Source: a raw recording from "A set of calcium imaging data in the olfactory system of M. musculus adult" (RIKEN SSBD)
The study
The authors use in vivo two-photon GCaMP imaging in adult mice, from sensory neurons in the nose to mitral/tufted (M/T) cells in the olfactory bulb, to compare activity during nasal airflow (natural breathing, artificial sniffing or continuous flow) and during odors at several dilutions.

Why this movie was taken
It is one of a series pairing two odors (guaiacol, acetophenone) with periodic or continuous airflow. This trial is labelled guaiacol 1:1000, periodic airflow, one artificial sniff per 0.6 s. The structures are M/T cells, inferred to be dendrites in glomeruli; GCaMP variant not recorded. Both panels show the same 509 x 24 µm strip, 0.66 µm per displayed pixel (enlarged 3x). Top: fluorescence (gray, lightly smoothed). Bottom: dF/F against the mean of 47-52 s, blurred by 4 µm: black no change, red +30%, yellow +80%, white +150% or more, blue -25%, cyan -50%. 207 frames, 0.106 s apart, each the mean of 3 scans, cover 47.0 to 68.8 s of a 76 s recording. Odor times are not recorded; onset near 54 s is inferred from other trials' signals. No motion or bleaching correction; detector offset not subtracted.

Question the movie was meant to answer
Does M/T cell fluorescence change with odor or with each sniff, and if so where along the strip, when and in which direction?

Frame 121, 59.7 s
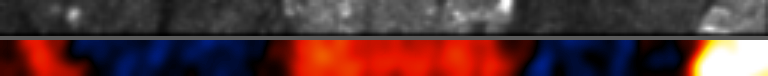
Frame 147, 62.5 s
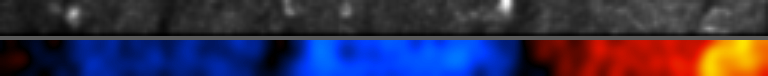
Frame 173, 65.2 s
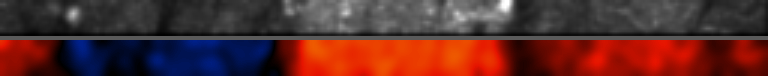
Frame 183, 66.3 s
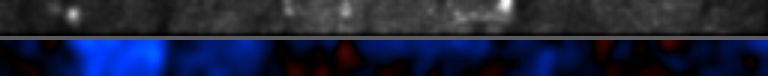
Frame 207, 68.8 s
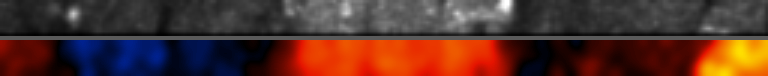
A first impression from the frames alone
Airflow response of the most guaiacol-responsive unit grows beyond its pre-odor size seconds after odor. Seen: peaks decline to about 15% by 65 s, then rise to about 37% at 66.5 s and 62-68% at 67.6-68.8 s, against at most about 20% before odor, with a return to about average between sniffs. The center and far block do not grow in proportion. The notes report the same growth in a repeat trial and none under continuous airflow. Inference: a biphasic aftereffect, in which receptors or circuit overshoot after adaptation and raise gain for airflow. Re-release of odor from mucosa or tubing is less likely but not excluded, because it too could be delivered in pulses.

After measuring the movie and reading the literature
Airflow response doubles seconds after the smell ends
In two of two recordings with the odor guaiacol and artificial sniffing, the spot in a mouse's smell center that responded most to the odor calmed down after it ended, then some six seconds later followed each sniff about twice as strongly as before the odor; whether clean air or leftover odor drives this is not settled.

The tests that would settle the cause are missing: no odor-free trial, odor or airflow log, sensory-axon imaging, or frames after 68.8 s. What follows concerns one glomerulus in two of two guaiacol trials with periodic sniffing.

Mitral/tufted dendrites in many glomeruli follow each artificial sniff even without odor. The end glomerulus is a modest follower but the strongest guaiacol responder. After the odor response ended near 60.5 s, its peaks fell to 14% by 65 s, against 10% on average and 18% at most before odor, then climbed to 63%. Sniff-locked amplitude rose 2.5-fold, and 2.1-fold in the repeat trial. In both, all four last sniffs exceeded every pre-odor sniff. The center and far-left strip changed by 9-12%, and the far and left blocks were weaker than before odor. The growth fills the territory of the odor response.

Could the processing produce this? Frame averaging and sparse sampling of each sniff can change a constant transient's apparent size by up to 1.36-fold, too little. Lateral drift, repeated frames and saturation are negligible. Axial motion is unmeasured. The excerpt limits the baseline to 7 s and ends during growth.

Is it air or leftover odor? Odor moved the end glomerulus 33-35 degrees earlier relative to the left block, whereas late responses lie 5-6 degrees from the pre-odor value. The far block and center agree that the late timing is nearer airflow. The far-left strip disagrees, though odor shifts that strip too. A second guaiacol-driven unit does not rise late. Under continuous airflow no rhythmic growth occurs, but a small irregular rise is present. A delayed change in the response to air is the best reading, at about even odds. Residual odor reaching only the most sensitive glomerulus is the main rival.

In the single acetophenone periodic trial, the end glomerulus grew little (0.12 to 0.19), while a left-middle unit rose from 0.09 to 0.97. Its timing moved by 80-90 degrees and other regions stayed altered. This shows that late growth depends on odor, not that the mechanism is shared.

Rebound from adaptation, altered transmitter release and relief from inhibition are all untested. The likely source paper could not be read and may plot these traces. The nearest paper opened, PMC3578271, describes brief OFF responses at odor end. The delayed, sniff-by-sniff growth was not found there or in the other passages read.

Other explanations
1. Residual guaiacol delivered in sniff pulses while receptors recover from adaptation (about 35%). For: same, most sensitive glomerulus; a trace could spare the left-middle unit; small irregular rise under continuous flow; far-left phase reference; far block raised and left block lowered for seconds. Against: late timing relative to 3 of 4 references; peaks at odor end were still 3.3-3.6 dF/F (no visible desensitization); no rhythmic growth with continuous flow.
2. Second odor pulse or stronger airflow (about 5%). Against: gradual over 4-5 sniffs; center changes by only 9%; far and left blocks are weaker.
3. Spontaneous fluctuation (about 5%). Against: similar delay and size in 2 of 2 trials, 4 of 4 last sniffs above the pre-odor range. For: only 7 s of baseline per trial.
4. Motion, focus, bleaching, averaging or scaling (about 5%). Against: lateral drift at most 0.25 px; sampling beat at most 1.36x; both panels agree; effect is regional and phase-locked.
Within the best explanation, sensory or presynaptic rebound and release from lateral inhibition are not separable. The left block is lower late than just after odor in both trials, which fits the second, but nothing tests it.

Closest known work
Nearest opened: PMC3578271 (passages): OFF responses in juxtaglomerular neurons and about 2% of responding glomerular regions. Same: activity after odor end. Differs: a transient at offset, not sniff-locked growth 6-8 s later in a strongly ON-responsive glomerulus. That delayed, rhythmic growth is what is left as new.
PMC8059884 (passages): facilitating, adapting and suppressive glutamate and calcium dynamics over odor inhalations, and slow return after offset. Differs: the passages concern the odor period, not a later response to air.
PMC4585128 (passages): habituation for minutes after 30 s of odor, largely peripheral. Differs: opposite sign, probed with odor.
PMC8474650 (passages): mitral/tufted adaptation beyond the input. Differs: a decrease.
PMC6397952 (passages): concentration increments and decrements coded per sniff. Differs: single-sniff scale.
PMC13116878 (passages): airflow responses in about half of glomeruli. Differs: no post-odor growth in the passages.
PMC7335155 (passages): antagonism in sensory neurons; no matching aftereffect in the passages.
Patterson et al. 2013 PNAS (odor afterimage) is from memory only, not found or read.

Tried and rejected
Tested and insufficient: saturation and repeated frames, lateral drift, scaling, sampling beat. Rejected: a global airflow increase and a slow calcium pedestal. My earlier phase argument used the center alone; with four references it is 3 for and 1 against, and the absolute clock is too uncertain to decide. The acetophenone left-middle growth was rejected as a replicate, because its phase shifts by about 80-90 degrees and left, far and far-left regions are shifted by about 135-160 degrees. Registration of movie 44 failed, so no drift figure is given. The late window was chosen after seeing the finding. Carry-over between trials cannot be judged: order and interval are unrecorded.

